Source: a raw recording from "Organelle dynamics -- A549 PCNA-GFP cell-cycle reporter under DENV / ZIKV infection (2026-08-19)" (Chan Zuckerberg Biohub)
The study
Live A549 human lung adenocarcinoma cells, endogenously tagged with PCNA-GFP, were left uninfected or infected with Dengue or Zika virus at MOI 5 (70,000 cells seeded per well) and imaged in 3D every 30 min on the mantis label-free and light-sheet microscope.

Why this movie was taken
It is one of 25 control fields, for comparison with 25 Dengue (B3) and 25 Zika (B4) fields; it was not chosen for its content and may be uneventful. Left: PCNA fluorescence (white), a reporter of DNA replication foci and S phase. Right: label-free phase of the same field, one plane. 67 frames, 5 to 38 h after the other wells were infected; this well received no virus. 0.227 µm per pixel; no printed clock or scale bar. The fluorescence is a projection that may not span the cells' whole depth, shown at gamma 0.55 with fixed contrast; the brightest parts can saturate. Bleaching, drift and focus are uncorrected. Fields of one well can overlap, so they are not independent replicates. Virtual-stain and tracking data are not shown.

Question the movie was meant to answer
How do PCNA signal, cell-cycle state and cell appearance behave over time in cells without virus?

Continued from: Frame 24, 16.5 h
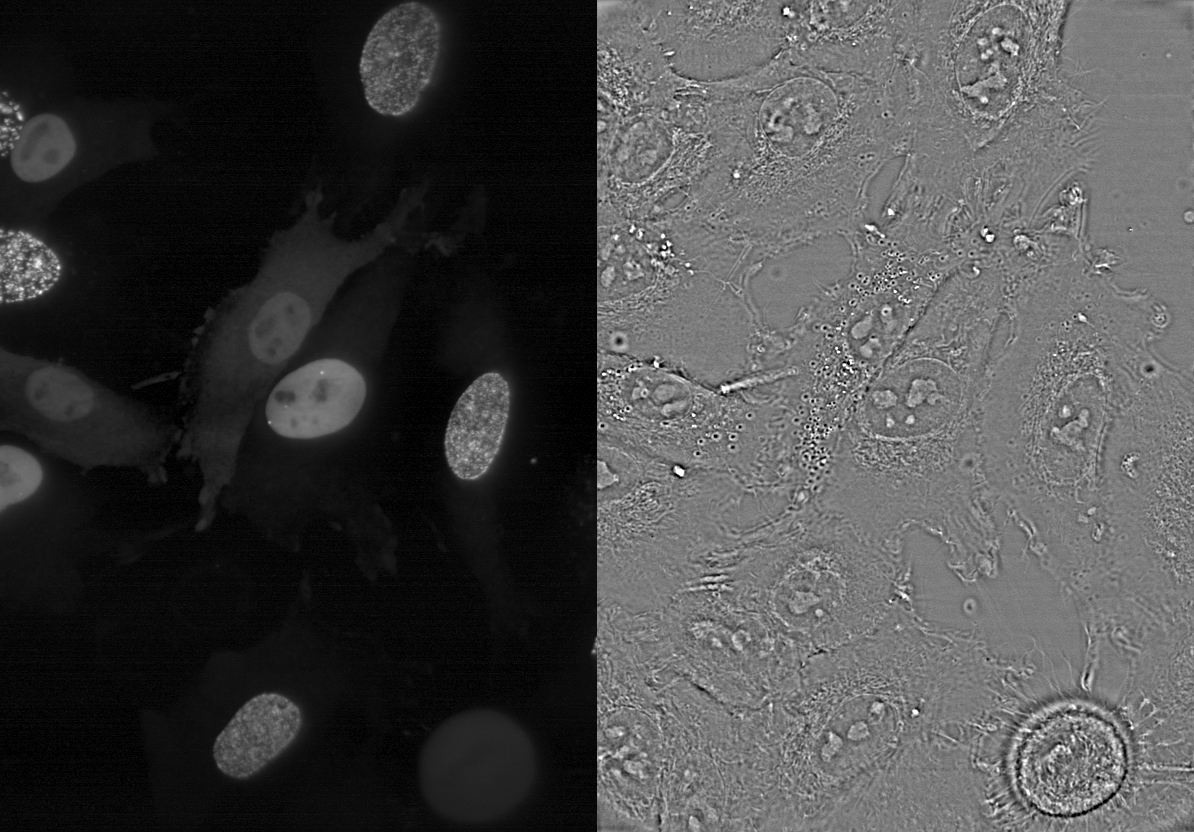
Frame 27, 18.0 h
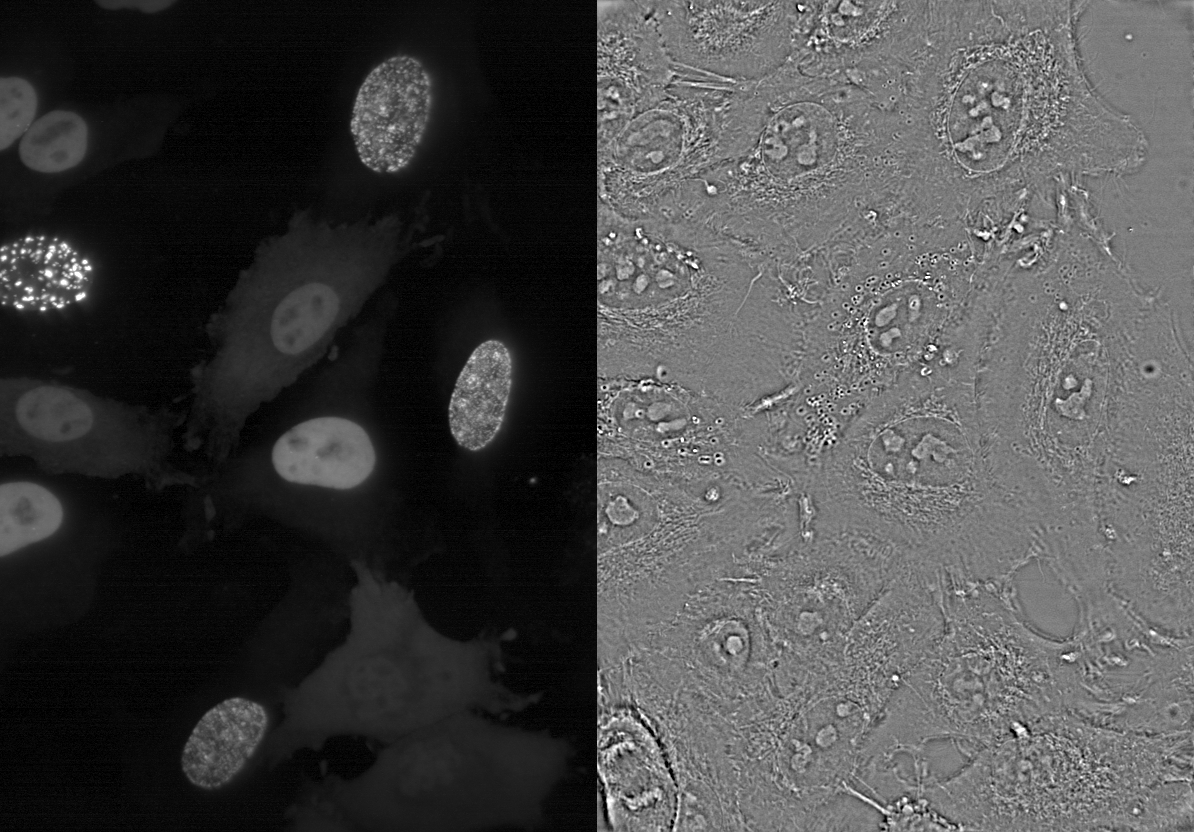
The second filmed G2 cell completes division. By 17 h the sphere has become two blebbing bodies; by 17.5 h they are already spreading, and by 18 h they are flat, with few blebs. PCNA still fills both cells almost evenly. Only faint nuclear outlines emerge, clearest in the upper daughter, so nuclei are probably re-forming with import barely begun. This lags the first pair, whose nuclei already outshone their cytoplasm by about 1.4 times an hour after cleavage. That pair remains in G1, with smooth, modestly enriched nuclear PCNA. The rod between them fragments and fades, suggesting that abscission is over, although it could be a shed retraction fibre.

At the left edge, one nucleus gathers its clamp into ever fewer, brighter clusters, as in late S, while its upper neighbour passes from foci to a nearly smooth nucleus between 17 and 17.5 h, another abrupt S-phase exit. The uppermost nucleus coarsens, probably toward mid S. Both entrants still replicate after more than ten hours. At the lower left an untagged cell in mitosis has two parallel bands, probably separated chromatids in anaphase, half an hour after its nucleus showed condensed strands.

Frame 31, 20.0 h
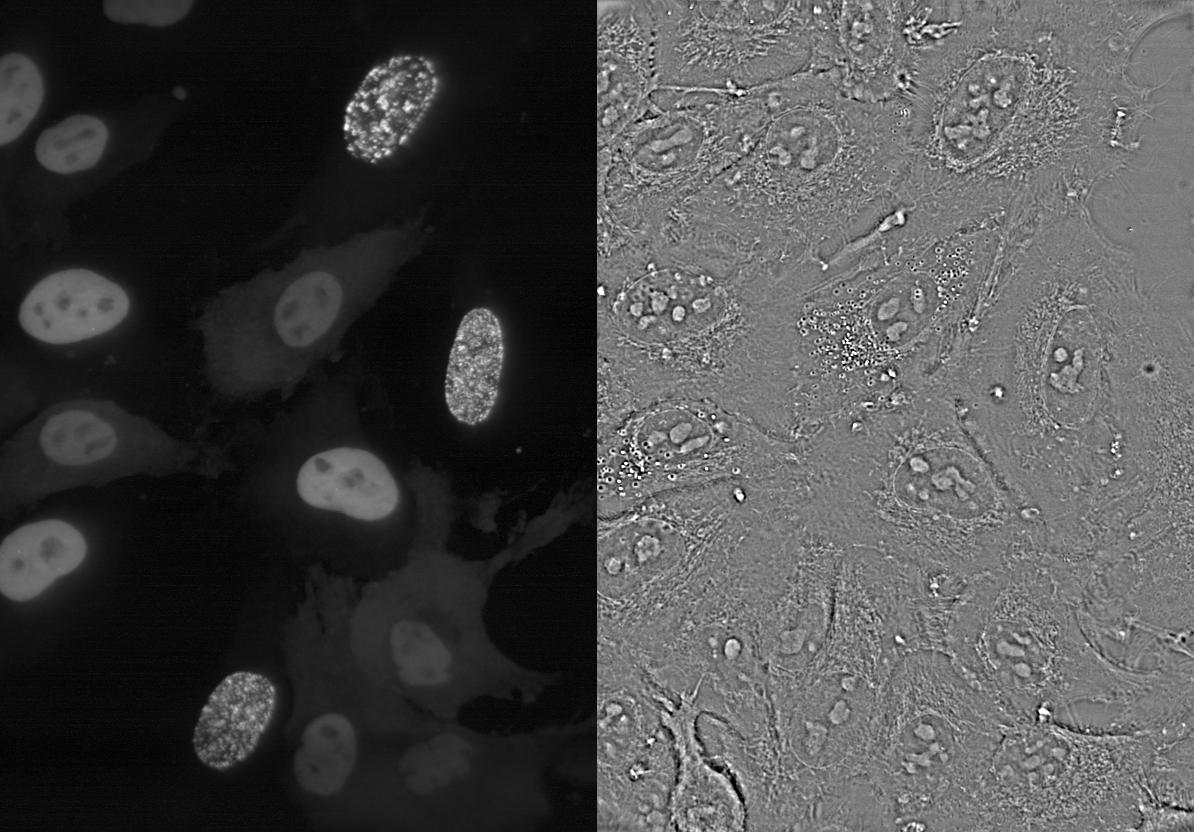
The late-S cell at the left edge ends replication and enters G2. PCNA fills its nucleus with bright clusters at 18 h, yet by 18.5 h only scattered points remain in a nearly smooth nucleoplasm, and by 20 h almost none. The nucleus stays bright, so clamps were unloaded rather than destroyed. The uppermost nucleus takes its place in the sequence: its foci merge into large clusters on dark nucleoplasm, as the earlier finishers' did just before release, so it is in late S.

The second pair of daughters establishes early G1. PCNA rises above cytoplasmic level around dark nucleoli, clearly in the upper daughter by 19 h and more faintly in the lower, so import into closed nuclei is under way.

In the first pair, the upper daughter retracts its tail, gathering refractile vesicles beside its nucleus; neither daughter has formed foci about six and a half hours after division. The upper-right cell remains in G2 after about 4.5 h. Both entrants still replicate at 12.5 h, with sharper foci hinting at slow progress toward mid S.

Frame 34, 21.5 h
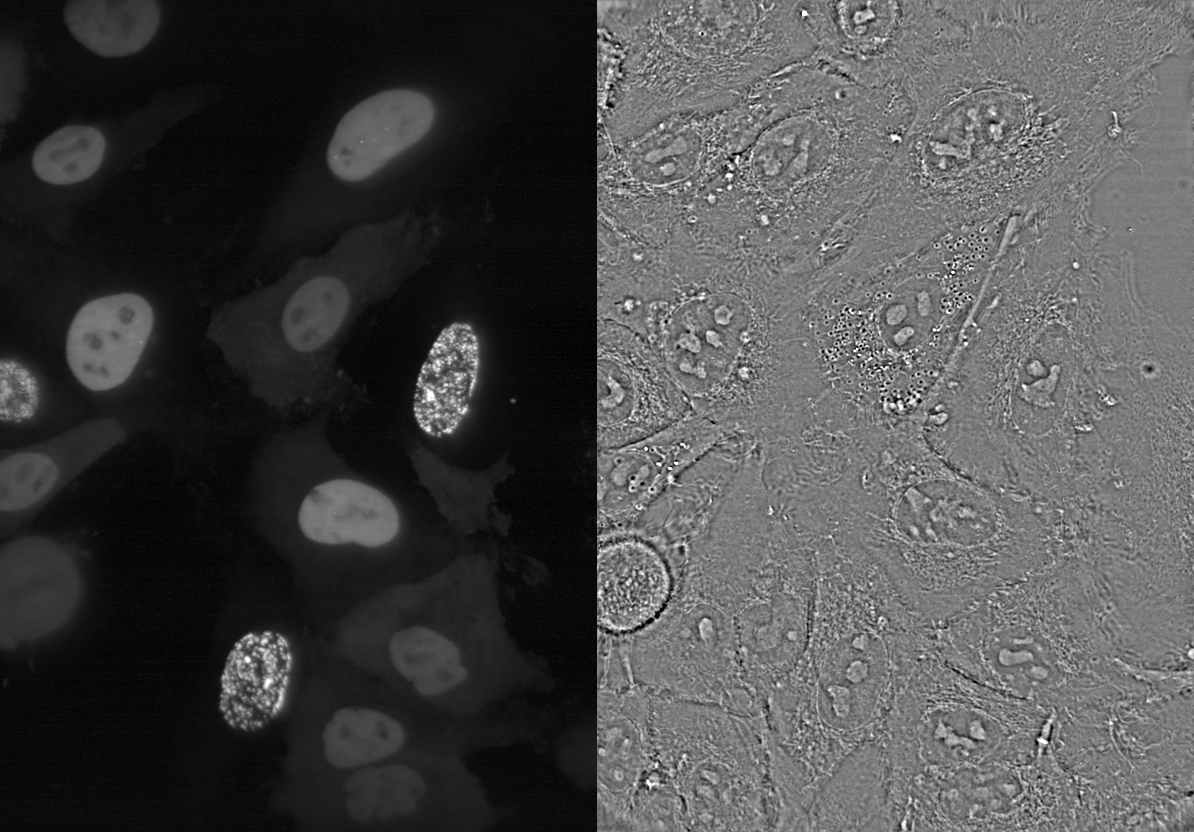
A G2 cell at the left edge enters mitosis about 7 h after its S-phase exit and shows what looks like a prophase step. At 20.5 h its nucleus still has a distinct nucleolus. By 21 h that dark patch has faded, consistent with nucleolar disassembly, and the cell draws in its margins while PCNA stays nuclear. By 21.5 h it is a sphere filled with diluted clamp, so the envelope opened within the last 30 minutes. A faint darker band inside may be chromosomes excluding PCNA.

The uppermost nucleus leaves S phase abruptly: large clusters at 20 h, scattered points at 20.5 h, nearly smooth from 21 h.

Both entrants now coarsen together, with brighter clusters on darker nucleoplasm after about 14 h of replication. This similar pace is compatible with their being sisters. The upper-right cell remains in G2 at about 6 h, longer than in the first two filmed divisions but not yet as long as in the left-edge cell. A replicating cell moves in from the left, while the filmed daughters in view still form no foci.

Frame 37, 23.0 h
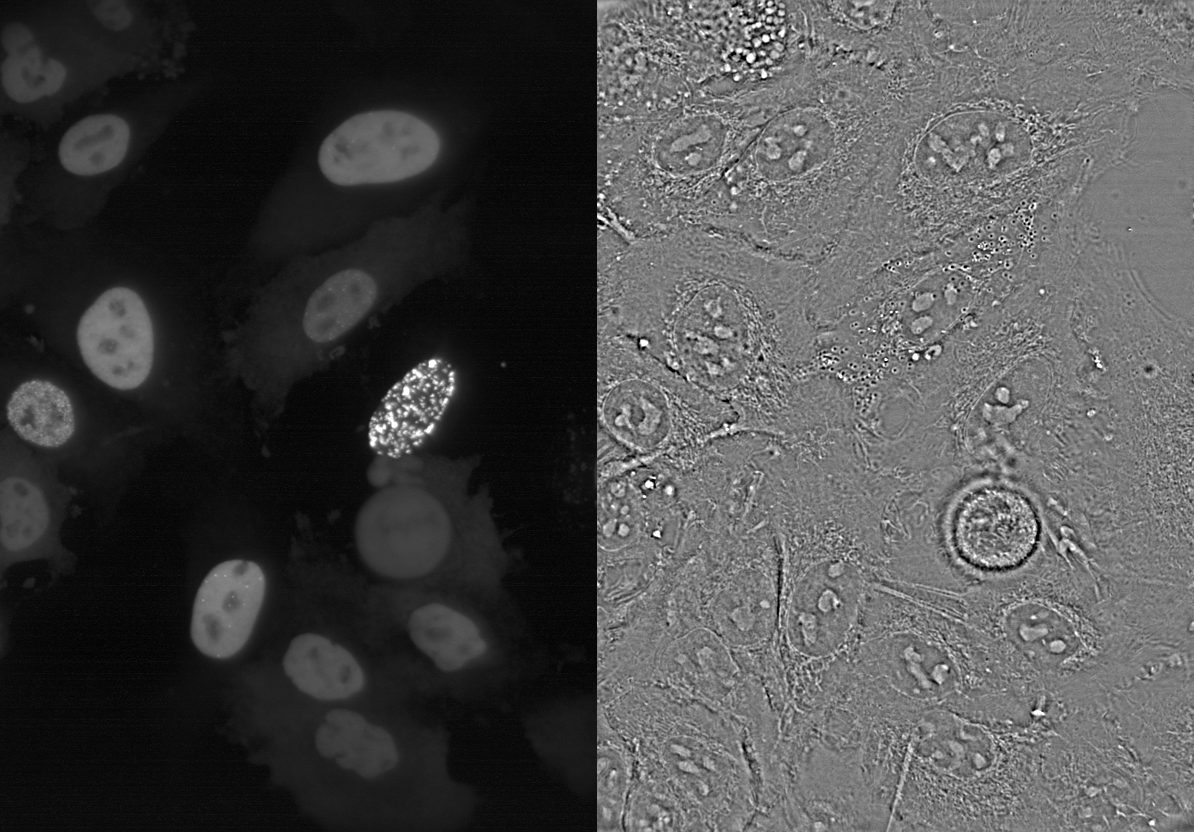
The lower entrant ends the first S phase filmed from start to finish. Large PCNA clusters at 22 h give way by 22.5 h to scattered, mostly peripheral foci on a raised diffuse background, and by 23 h to a smooth G2 nucleus with a few points. Replication therefore took about 15.5 h, twice the 7.2 h measured by live PCNA imaging in HeLa cells (PMC3447815); light stress or the tag could contribute, but this movie cannot show it. Its presumed sister still holds coarse late-S clusters, so their timing has begun to diverge.

The G2 cell between them enters mitosis after about 7.5 h. By 22.5 h its nucleus loses nucleolar detail and its body pulls into taut arms, while PCNA stays nuclear; by 23 h it is a sphere filled with diluted clamp. A faint darker band may be a metaphase plate excluding PCNA.

The left-edge mitotic cell has cleaved by 22 h, and its daughters respread. At the upper left, a blebbing cell with a dim, re-forming lobed nucleus appears by 22 h, probably a daughter of the G2 cell that had slipped past the edge; a cell at the upper edge rounds at 22 h and gives a daughter nucleus by 23 h. The vesicle-rich daughter shows its first scattered points, possibly early replication sites.

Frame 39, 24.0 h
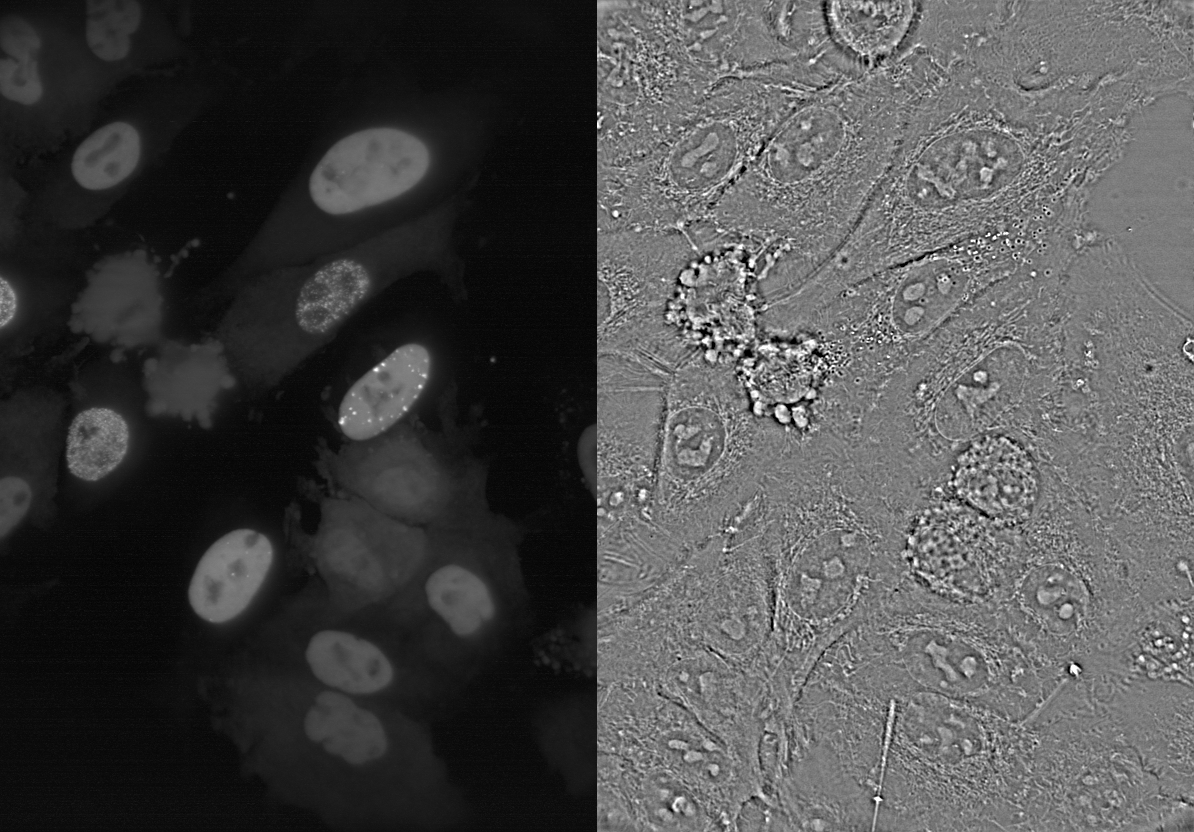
The vesicle-rich daughter of the first division enters S phase, giving the first G1 filmed from start to finish, about 10 h. Its sparse points at 23 h become fine foci across the nucleus by 23.5 h and stronger clusters by 24 h, so those points were probably the first replication sites.

The remaining entrant finishes as its presumed sister did: bright clusters persist at 23.5 h, but by 24 h scattered, mostly peripheral foci remain as diffuse PCNA rises. Its S phase lasted about 16.5 h, roughly an hour or more longer.

A G2 cell on the left shows how fast mitosis runs. Its nucleus is intact at 23 h; at 23.5 h the rounding cell is filled with diluted clamp, crossed by a thin dark band, probably chromosomes at metaphase; by 24 h two blebbing bodies have separated. The other mitotic cell cleaved by 23.5 h, and its daughters already spread, with faint nuclear outlines suggesting envelopes re-forming. An untagged cell at the upper edge has rounded, probably for mitosis.

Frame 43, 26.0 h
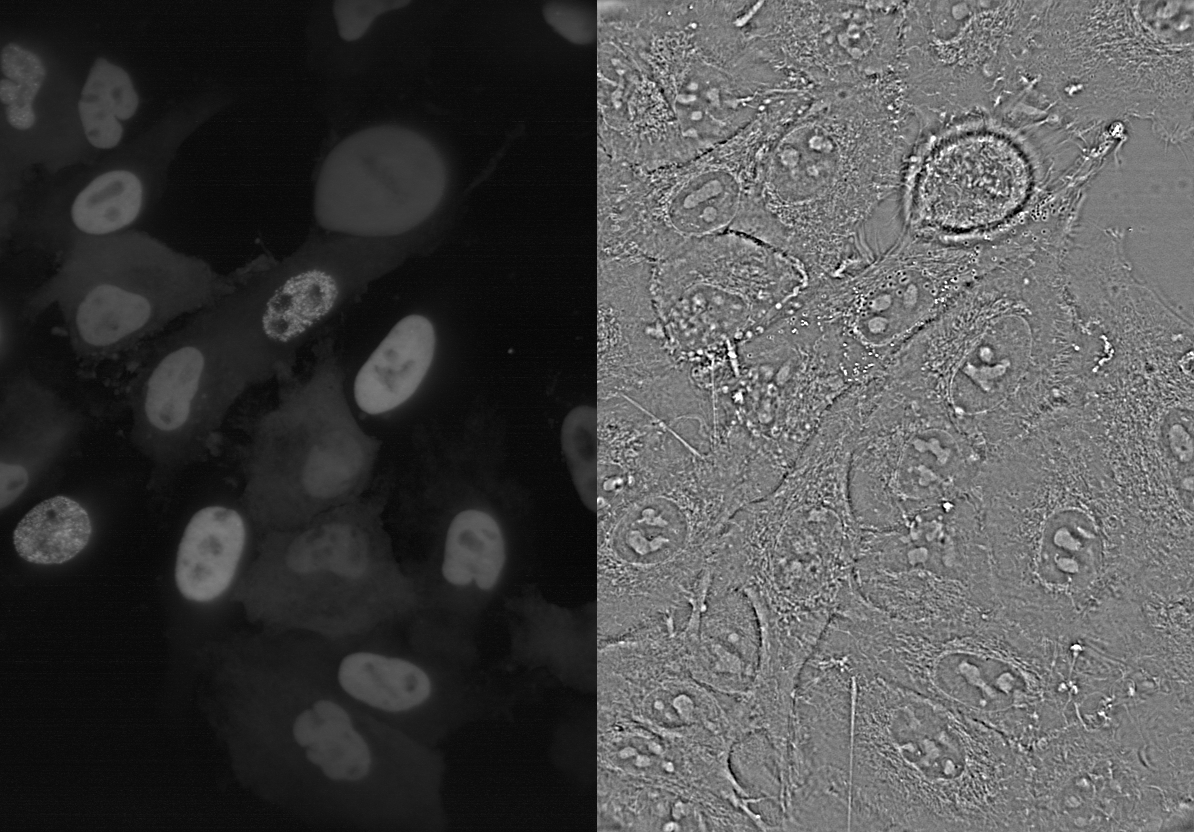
The large uppermost cell enters mitosis about 5 h after its S-phase exit. At 25.5 h its margins pull into taut arms and its nucleoli blur in phase while PCNA stays nuclear. By 26 h it is a sphere filled with diluted clamp, crossed by a faint dark band, probably chromosomes, so its envelope opened within that half hour.

The second entrant completes its exit from S: the peripheral foci of 24 h are gone by 24.5 h, and both presumed sisters now wait in smooth G2.

The left pair of daughters re-forms nuclei quickly. PCNA is already enriched there by 24.5 h, half an hour after they were blebbing bodies, and both flatten. The central pair, separated by 23.5 h, still shows only weak enrichment, so PCNA recovery differs between families, through import, clamp amount or cell thickness.

At the upper left, the lobed nucleus that appeared after an edge division at about 21.5-22 h gains fine foci by 26 h, suggesting S-phase entry after a G1 of only about 4-4.5 h, if it was born then. Its similar neighbour, from the upper-edge division, stays smooth.

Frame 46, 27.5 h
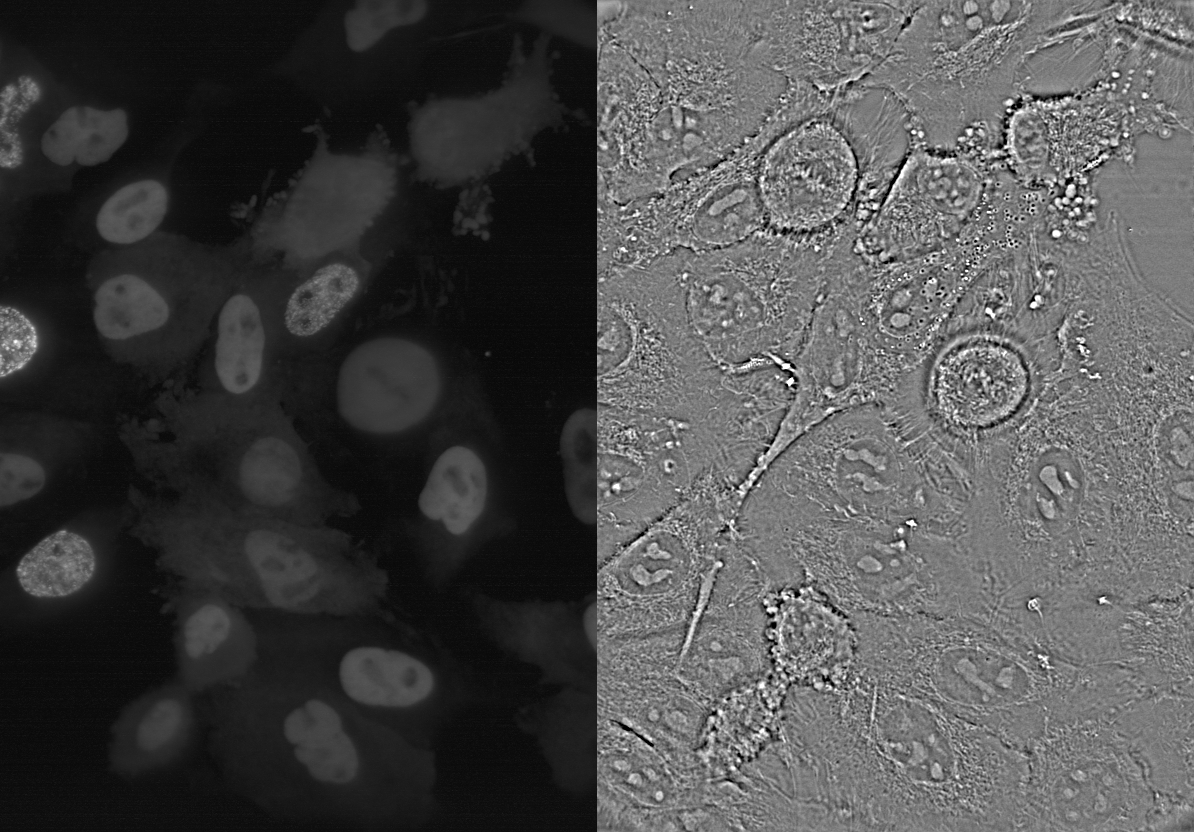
The presumed sisters divide about an hour apart, carrying their staggered S-phase exits through G2s of similar length, roughly 3-3.5 h. The lower one keeps PCNA in an intact nucleus at 26 h, is a rounded cell filled with diluted clamp by 26.5 h, and has cleaved by 27 h. The other keeps its nucleus until 27 h and by 27.5 h is a sphere crossed by a faint dark band, probably a metaphase plate. S-phase entry to mitosis therefore took about 19-20 h.

The uppermost cell pinches at its middle at 26.5 h, fitting anaphase or cytokinesis, and gives two daughters by 27 h. By 27.5 h they spread and bleb with no clear nuclear PCNA, although phase suggests a nucleus in one. The lower entrant's daughters, still rough with blebs, already concentrate clamp in nuclei, so recovery differs even between families of matched age.

The lobed upper-left nucleus strengthens its foci, supporting S-phase entry. An untagged neighbour rounds up, probably in mitosis.

